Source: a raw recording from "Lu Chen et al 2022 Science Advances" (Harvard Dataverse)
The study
Six head-fixed mice were filmed with a miniscope and a behaviour camera during air, heat or von Frey filament stimuli to the face, with full whiskers or no whiskers; further mice had fibre photometry. The authors' code scores stimuli, whisking and wiping.

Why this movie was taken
It is one session of that collection, and the excerpt was not chosen for what it shows. Awake C57 mouse c2h2 is on a wheel, whiskers trimmed off. Synapsin-GCaMP6f reports calcium in layer 2/3 of barrel cortex, around the C2 barrel (one-photon). A halogen lamp heats the whisker pad for 4-5 s every 20-30 s; here it is on in frames 21-46 (121.6-126.8 s) and 123-148 (142.1-147.2 s). Large left panel: smoothed local dF/F with broad background changes subtracted, black = each pixel's 30th percentile, white = +9.6%; vessel outlines can come from motion or blood volume. Top right: raw fluorescence, same field at half size. Bottom right: camera view of the mouse, log contrast, nearly dark with the lamp off; whisk cycles are not resolved. 160 frames, 0.2 s each (mean of 4 at 20 Hz), 117.6-149.6 s of a 38-min recording. Brain panels are rigidly motion-corrected, contrast fixed. Camera sync is approximate, so sub-second lags are unreliable. Pixel size unknown.

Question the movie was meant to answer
Does calcium activity in this field, or the mouse's visible behaviour, change around noxious heat to the face when the whiskers are trimmed, and if so where and when?

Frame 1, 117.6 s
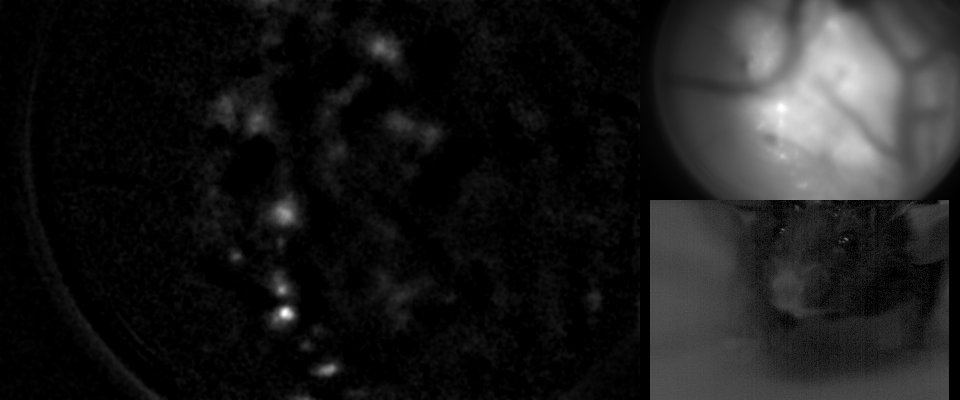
The barrel cortex is idling between stimuli, with a sparse set of layer 2/3 sites active about 4 s before the lamp comes on. Synapsin drives GCaMP6f in neurons generally, so excitatory cells and interneurons both contribute, and each flash reports calcium entering during spiking, outlasting the spikes by a few hundred milliseconds. From other work, touch and noxious heat on the whisker pad excite trigeminal afferents, heat largely through TRPV1-bearing and related nociceptors. Their signals cross in the brainstem and reach somatosensory cortex through the thalamus, but not evenly: in anaesthetised mice, 45-50 °C on the whisker pad raised layer 2/3 firing in the dysgranular zone beside the barrels and not in the barrel field itself (PMC9243138). Trimming removes the hair shafts as levers for touch, but leaves the follicles, the skin endings and the muscles that move the pad. The heat trials therefore ask whether a skin-borne noxious input changes this network, or the mouse's behaviour, without ordinary whisker contact.

Calcium is elevated in a few compact spots strung along one side of the field, with fainter, broader patches nearby; these are probably somata or small groups blurred by one-photon scatter. Most of the window sits near its low baseline, and surface vessels shadow the raw fluorescence. The mouse's face is dimly visible, with no paw at the snout. One frame cannot show whether it is whisking or running, so this activity may be spontaneous or movement-related.

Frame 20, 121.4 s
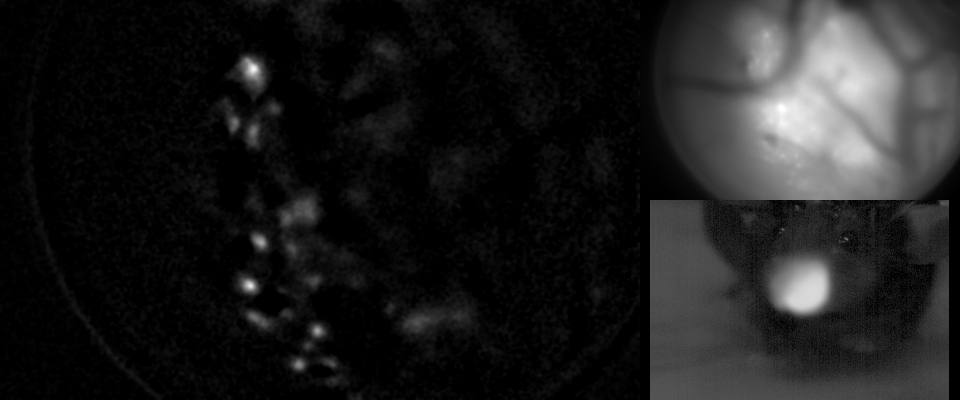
Before heat could matter, the layer 2/3 population had already changed which sites were active, probably in step with the mouse's own movement or internal state. A compact group farther along the active strip, beside the large surface vessel, brightened by 118.8 s and stayed elevated. Sites at the strip's opposite end rose as some initially bright ones faded, while a diffuse patch nearby appeared around 119.6 s. Activity persisting over seconds suggests repeated spiking, since GCaMP6f decays faster than that.

Meanwhile the dark body outline shifted repeatedly beside the head, and a pale shape, probably a paw, came and went below the face, so the mouse was likely stepping on the wheel. Locomotion and whisking raise barrel-cortex activity in other studies, but the link here is a guess.

The lamp has now just lit the snout. The cortex shows no field-wide jump and the paw is not at the face; skin probably needs time to warm before heat nociceptors fire strongly.

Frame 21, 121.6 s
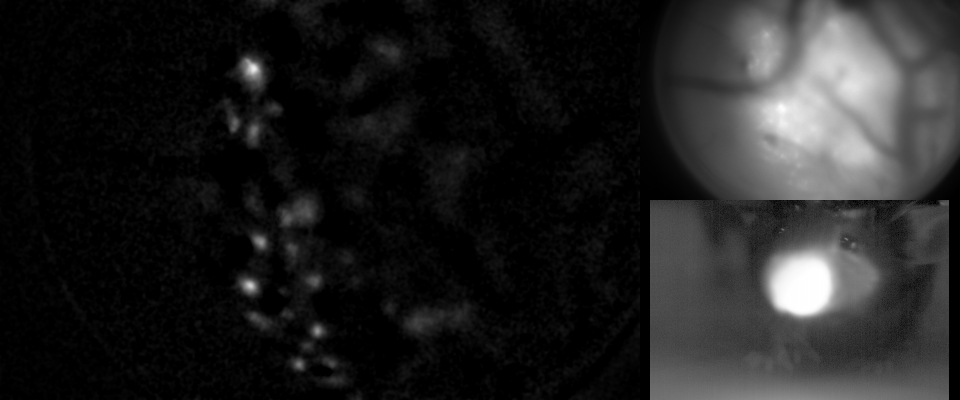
The lamp is heating the whisker pad but is still ramping up, and the layer 2/3 network has not yet visibly responded. The same compact sites stay calcium-elevated along the active strip, including the group beside the large vessel, and the small brightness differences between them are within ordinary flicker. This activity began before the heat, so it cannot be a heat response. It also makes a useful baseline for any later recruitment.

A delay is plausible. Radiant heat must first raise the temperature at nerve endings in the skin, and in other work TRPV1-type channels open strongly only above roughly 42-43 °C. The lamp's light could alert the mouse sooner, so a later change need not be purely nociceptive.

The brighter scene shows the muzzle, an open eye and pale digits low beneath the snout, probably a forepaw at the wheel. The paws are not wiping the face. The digits are probably revealed by the light, so their appearance alone is not evidence of movement.

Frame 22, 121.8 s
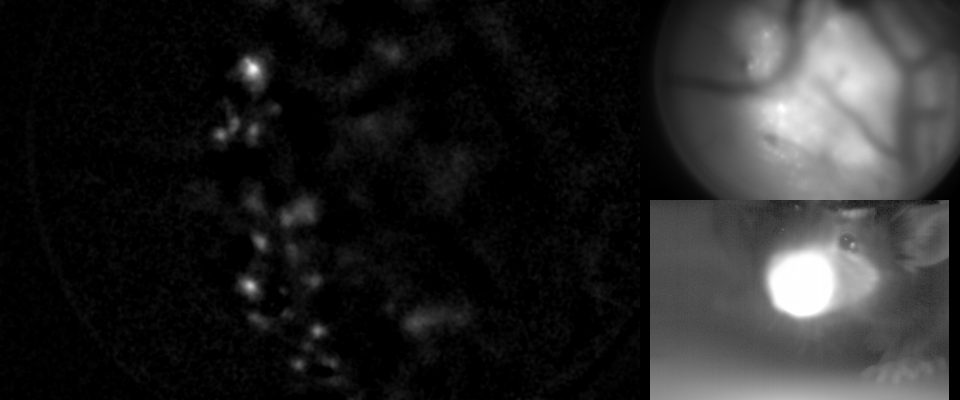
The mouse is probably stepping on the wheel as the heat begins, while its layer 2/3 network still shows no broad response. The digits beneath the snout are gone, and a paw with spread digits now rests farther back, below the ear. It could be the same forepaw swept backward or a different paw, but the change of place is too large for lighting alone and strengthens the earlier locomotion reading. No paw reaches the heated face, so this is not wiping. The face is brighter again as the lamp keeps ramping up.

In cortex, the previously active sites persist nearly unchanged. One small spot beside the cluster near the large vessel has brightened, perhaps a neuron beginning to fire, but it must persist to stand out from flicker. With the skin only just warming and the mouse moving, that spot cannot yet be assigned to nociception.

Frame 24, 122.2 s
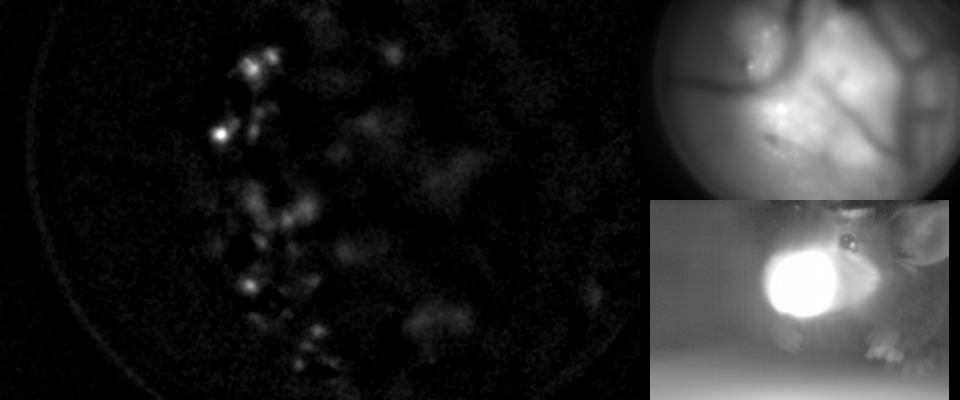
The mouse is now stepping vigorously, and a few layer 2/3 sites become more active about half a second into the heat. Forepaw digits reach forward beneath the snout at 122.0 s; by 122.2 s one paw is blurred there and another lies well behind, below the ear. These alternating positions support running, which was probably already under way before the lamp. No paw is seen on the face, though glare could hide brief contact at the snout.

In the pocket of cortex bounded by the large vessel, one compact site brightens sharply and holds across two frames, while a second beside the main cluster rises more gradually. Their neighbours dim slightly, so local neurons are probably changing their firing rather than the whole network switching on. The window's rim also brightens, hinting at slight brain motion, so the faint broad patches are weak evidence. Early heat, light or running could drive the focal rises; one trial cannot separate them.

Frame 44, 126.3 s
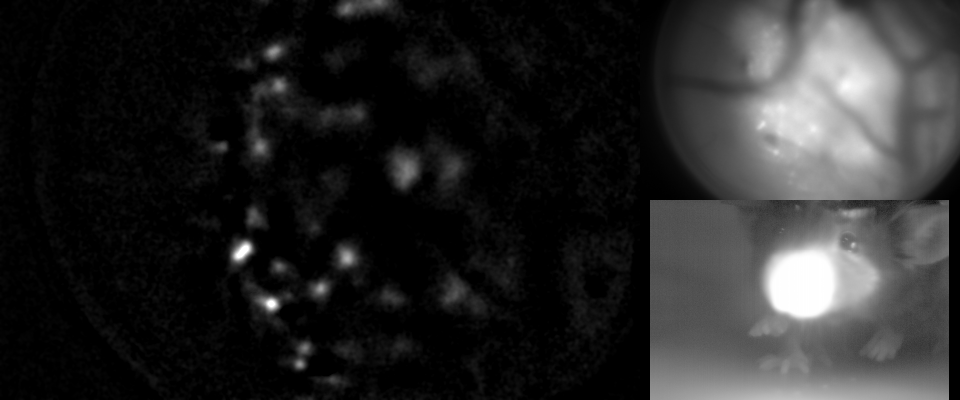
Through about four seconds of heating, the layer 2/3 network both changes which sites are active and gradually recruits more of them. The area above about 2% dF/F nearly doubles from lamp onset to 126.3 s, late enough to fit skin warming rather than the light itself. The early riser by the large vessel winds down from 123.6 s, so it was not the start of a sustained heat response. A mid-strip site then peaks and declines over two to three seconds, suggesting tapering repeated spiking. A compact site toward the field's edge rises at 122.6-123.2 s and stays up. A site off the strip strengthens from 124.8 s, and a strip site and an edge-side site climb steeply from about 125.5 s, with matching raw brightening that supports real calcium entry.

The broadest change is a mid-field patch flanking a small vessel. It appears about 1.6 s after lamp onset and reaches a plateau by 125.5 s, when raw fluorescence there stands about 7% higher relative to the rest of the field. Its delay rules out stray lamp light. It may be neuropil or out-of-focus cells, although blood volume could contribute.

Ongoing running could also drive this build-up. The forepaws keep changing position and wheel markings slide past at 124.0-124.2 s; no wiping stroke is visible.

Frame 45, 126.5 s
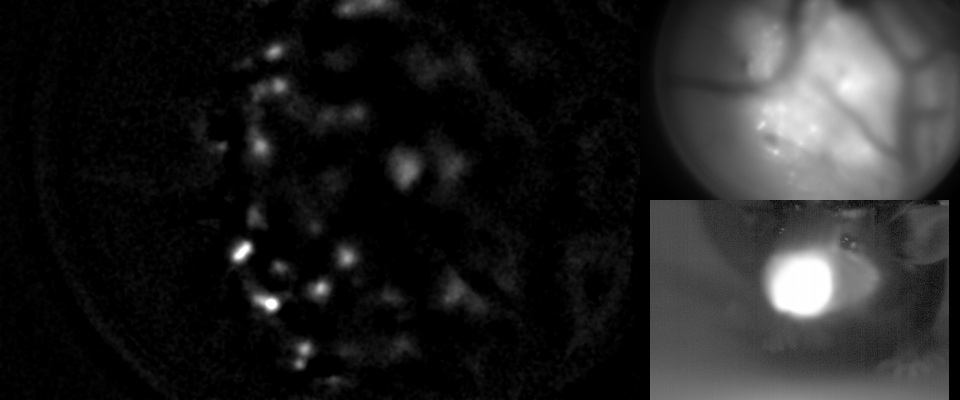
The mouse keeps stepping as the lamp begins to fade, and layer 2/3 activity is at its most extensive so far, covering nearly twice the pre-heat area. The face and background are dimmer, yet the snout remains saturated, so radiant heating is falling but has not ended. Warmed skin cools more slowly than a lamp dims, so any nociceptor firing would probably outlast this change.

The intense site along the active strip stays strongly calcium-elevated and the mid-field patch holds its plateau, which suggests continued spiking. The edge-side site, already climbing for almost a second, now spreads slightly toward its neighbour; its steady rise makes a firing cell likelier than flicker. No shared drop accompanies the dimming.

The paw below the ear is gone from its place, and digits now show lower and farther back. Dimming hides some detail, but this displacement still fits a stride. No wiping stroke is visible, though glare still covers the snout.

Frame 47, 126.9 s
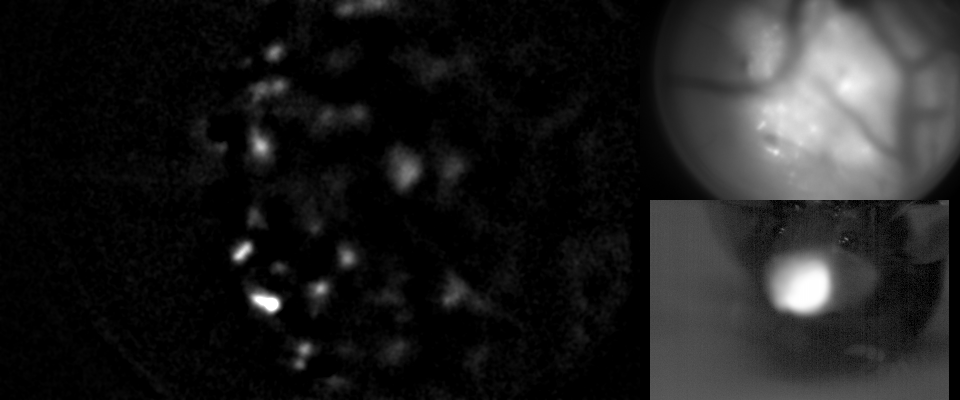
As heating ends, layer 2/3 shows no shared off-response; instead, one small local group is still being recruited. The edge-side site has extended further and brightened over two more frames, and stays at the top of the display range. Its neighbours keep their positions, so brain motion is an unlikely cause. Probably an adjacent neuron has joined it, or the same cell and its nearby processes are firing more. The intense site next to it dims slightly, while most others hold, including the mid-field patch.

This rise began while the snout was still brightly lit, so lamp-off did not trigger it. Lingering skin warmth could sustain nociceptor input, but the mouse is still stepping: forward and rear paws are both visible at 126.7 s, then only the rear one, its digits now flattened. Movement therefore remains an equally good explanation. The paws stay below the face, with no wiping visible as the glare shrinks.

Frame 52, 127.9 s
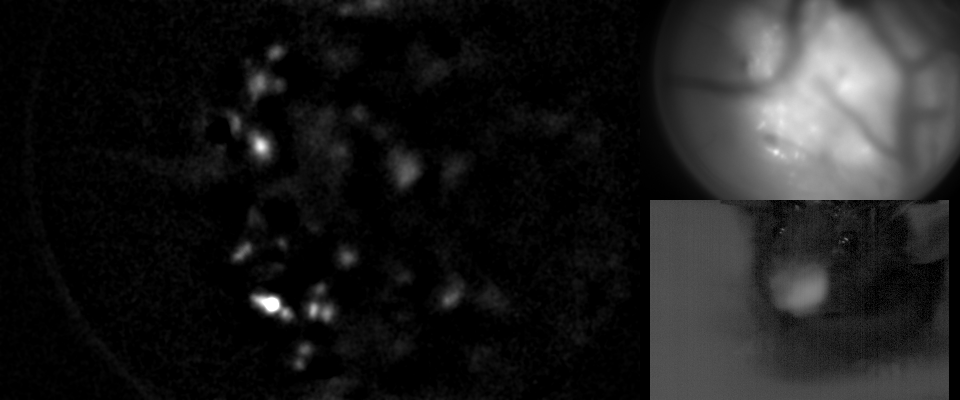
In the first second after heating, layer 2/3 keeps redistributing its activity rather than falling silent, though the total active area shrinks by about a quarter from its late-heating peak. The intense strip site dims steadily to a moderate level, more slowly than GCaMP6f would after an abrupt stop, so its firing is probably tapering. Its partner toward the field's edge stays at the top of the display range, and from about 127.7 s a small extension appears beside it. A nearby faint group resolves into two or three brighter spots from 127.3 s, and a site in the pocket bounded by the large vessel brightens and holds. These opposite changes among close neighbours argue against one shared off-response.

The mid-field patch, level through late heating, begins to fall after 127.1 s. That timing follows the lamp, as a heat-driven signal should, but a vessel outline brightens too and one trial proves little.

The mouse is still moving: its body outline shifts repeatedly, and the rear digits vanish and reappear at 127.7 s. As the glow fades, the snout becomes clearer and no paw covers it. Residual skin warmth and locomotion both remain plausible drives.

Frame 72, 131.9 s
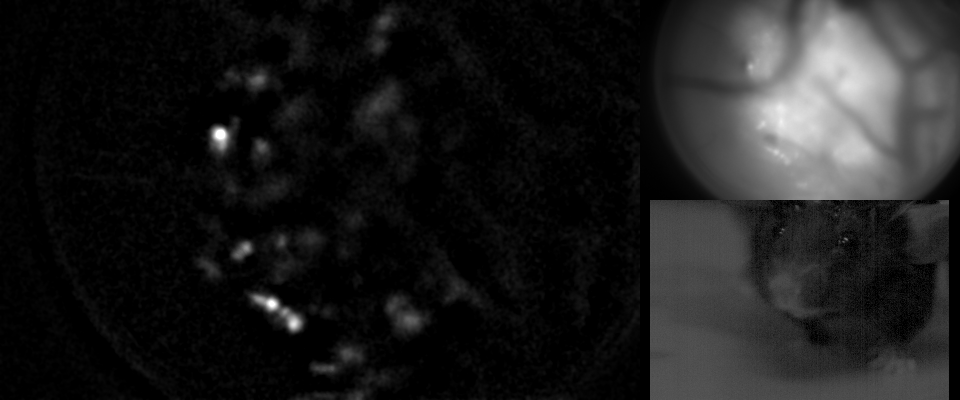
Layer 2/3 activity keeps turning over for five seconds after heating, with some local groups firing while others fade. The strip site that seemed to be tapering surges back by 128.3 s, stays intense for over a second, then declines over about two seconds, so its earlier fall was a lull rather than the end of its firing.

Next to it, the edge-side group becomes a chain of separate spots, and its brightest point shifts to the far end by 130.5 s. Synaptic spread takes milliseconds, so this is probably neighbouring neurons firing in turn, not a travelling wave. The early riser beside the large vessel, silent since about 125 s, fires again around 129.9 s and stays intense; a matching bright point in the raw fluorescence supports real calcium entry. The mid-field patch instead fades almost to baseline by about 130.5 s.

The snout glow is gone by 129.3 s, and the body outline and digits keep shifting below an uncovered face, without wiping. Similar turnover preceded the lamp, so ongoing internal or movement-related drive looks likelier than lingering heat for these compact sites, though neither is excluded.

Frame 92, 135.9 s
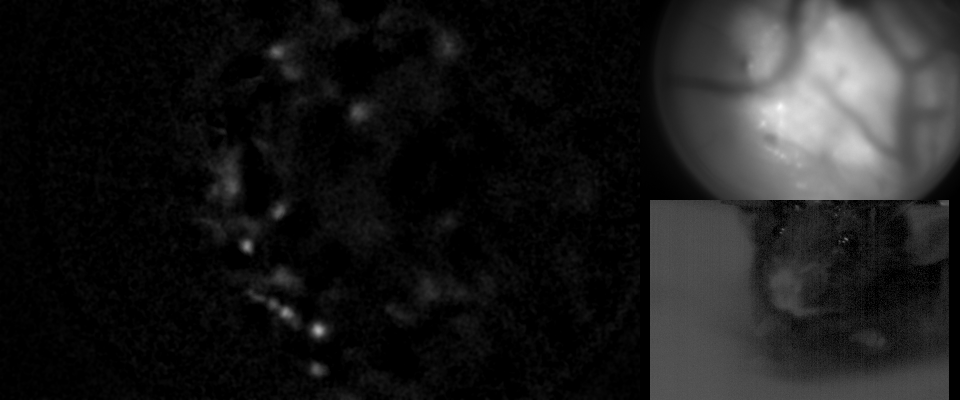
The layer 2/3 network becomes quieter from five to nine seconds after the heat, as its strongest sites wind down and weaker ones take turns. The intense site beside the large vessel fades by 133.9 s, and its bright point in the raw fluorescence is lost too, supporting a real fall in calcium. The chain toward the field's edge dims over several seconds, so its firing probably tapers.

Some sites then return in place. A mid-strip site rises at 132.5 s, nearly vanishes by 134.5 s and is back at 135.3 s; one member of a faded pair and the chain's far end also recover. The same neurons are probably firing in separate bouts. A diffuse patch near the vessel is less certain, since blood volume could contribute.

The body outline and paws keep shifting beneath an uncovered face, without wiping. Movement therefore continues as peak activity drops, so stepping alone does not set it; waning arousal or a slow after-effect of heat are both guesses.

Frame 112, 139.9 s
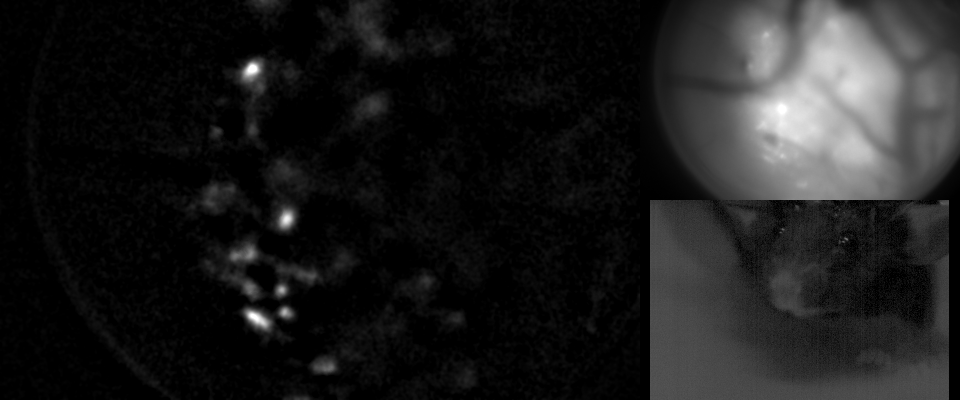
The layer 2/3 network rebounds from its quiet spell with the lamp off, about 10-13 s after heating, so activity this strong does not need concurrent heat. Sites fire in overlapping bouts. One at the field's edge climbs from 136.5 s, stays at the top of the display range for over a second, then fades. The site by the large vessel that had faded by 133.9 s fires again, peaking near 137.7 s before it declines. Its neighbour in the same pocket, active before the first heating, and a mid-strip site take over from 138.5 s, each matched by a bright point in the raw fluorescence at 139.9 s, which supports real calcium entry. The same neurons probably join repeatedly in separate bouts. Vessel outlines and the window rim also change, so broad patches remain doubtful.

The mouse shifts its body as this begins: its dark flank widens beside the head by 136.5 s and stays variably broad, with no paw on the face. A change in stepping or arousal may drive the rebound, but that is a guess. The recovery weakens my earlier idea of a simple waning heat after-effect, and leaves a raised baseline before the next trial.

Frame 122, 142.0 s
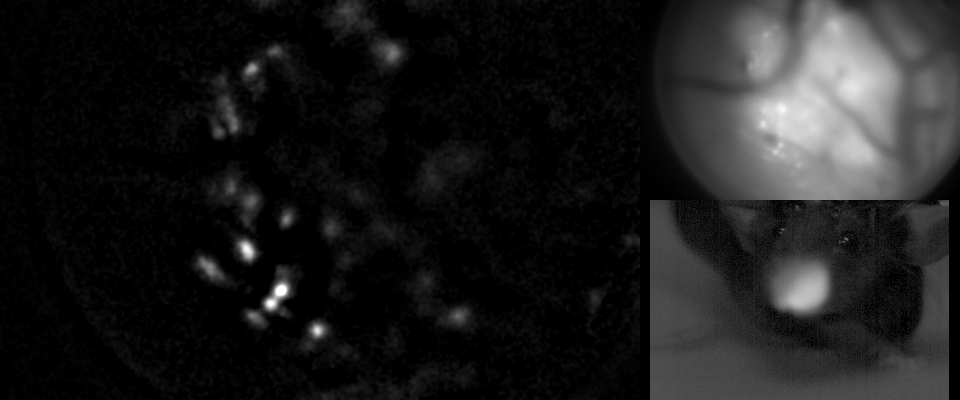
Layer 2/3 shifts its activity to a new set of sites before the second lamp pulse, so these recruits form a pre-stimulus baseline rather than a heat response. The sites beside the large vessel and at mid-strip that had taken over by 139.9 s wind down over about two seconds, as does a site toward the field's edge. Meanwhile one member of the edge-side cluster strengthens from 140.3 s, and by 141.3 s an immediate neighbour, an outer-flank site and another site nearer the edge have joined. These rises and falls among close neighbours suggest separate bouts of firing.

The mouse keeps stepping: digits appear behind and below the head at 140.5 s, then vanish, and its flank outline keeps shifting. No wiping is visible.

At 142.0 s the lamp has just lit the snout. An elongated patch newly visible beside the large vessel is the one change near onset, but skin has hardly had time to warm, and slight brain motion could contribute, so it must persist to count.

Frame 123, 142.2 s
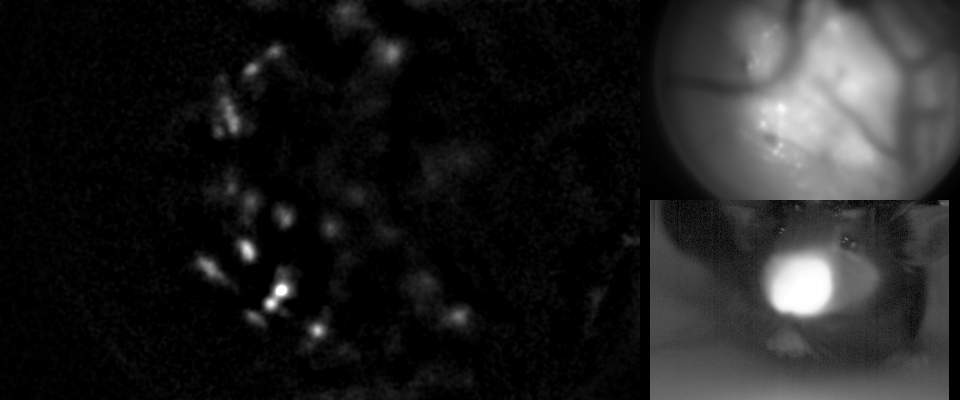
As radiant heating ramps up for the second time, the layer 2/3 network carries on with its pre-stimulus pattern. The brightest pair in the edge-side cluster, the outer-flank site and most of the strip keep their places and nearly their brightness, so there is no shared onset response. The snout now saturates the camera, but skin has had only a fraction of a second to warm, so strong nociceptor firing is probably still to come.

The elongated patch beside the large vessel holds and gains a slightly brighter core. It passes the first test of persistence, although two frames at lamp onset do not make it a heat response. A nearby spot dims while a mid-strip site broadens slightly, which fits the ongoing turnover.

A forepaw with digits now shows low beneath the snout. The added light may simply reveal it, so it is not by itself proof of a step. It lies below the heated pad, with no wiping visible.

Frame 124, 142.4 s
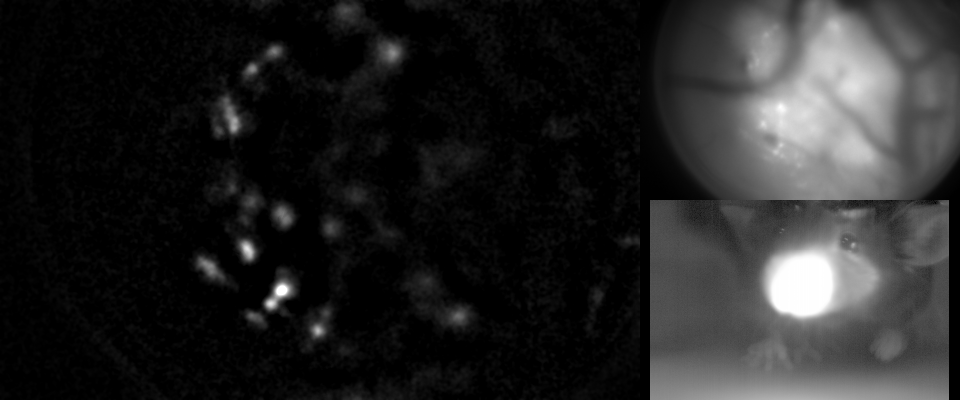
The mouse is stepping as the second heating begins, while its layer 2/3 network still shows no shared response. The forepaw beneath the snout changes from a compact shape to splayed digits set lower. Farther back, a rounded paw now stands out below the ear, where only faint digits showed before. Fuller lamp light helps reveal them, but the changed shape and position of the front paw need real movement. This settles the doubt I left at 142.2 s in favour of a step, and both paws stay clear of the visible face, so this is not wiping, although glare could hide contact at the snout itself.

In cortex, the edge-side pair, the outer-flank site and the strip sites hold their places and nearly their brightness. The elongated patch beside the large vessel persists for another frame without growing, so local firing probably continues there. Because it appeared right at lamp onset, before much warming, movement, light-evoked alerting or ordinary turnover explains it at least as well as nociception.

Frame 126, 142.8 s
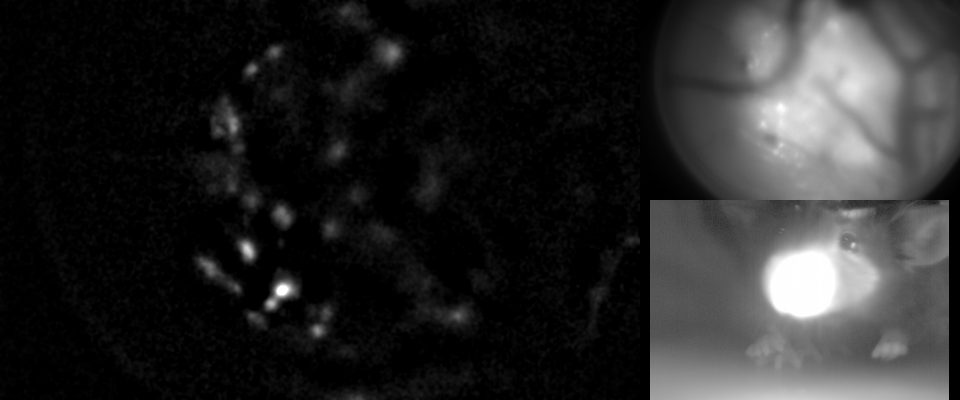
The mouse is running as its whisker pad warms, and layer 2/3 makes only small local changes about 0.7 s into the second heating. At 142.6 s the splayed forward digits are gone, leaving a blurred shape under the snout, while two sets of digits lie behind. By 142.8 s, digits reach forward again and one paw is planted below the ear. This rapid exchange fits alternating strides, with no visible wiping.

In cortex, a mid-field site absent at 142.4 s appears and strengthens over two frames, so a neuron or small group there has probably started firing. A weak companion beside one edge-side site also rises while that site dims. The elongated patch near the large vessel is losing brightness, which suggests a brief bout rather than growing heat drive. The brightest edge-side site and the strip hold steady. Early nociceptor input is possible, but running and ordinary turnover explain these changes equally well. A vessel outline also brightens, so the faint haze remains doubtful.

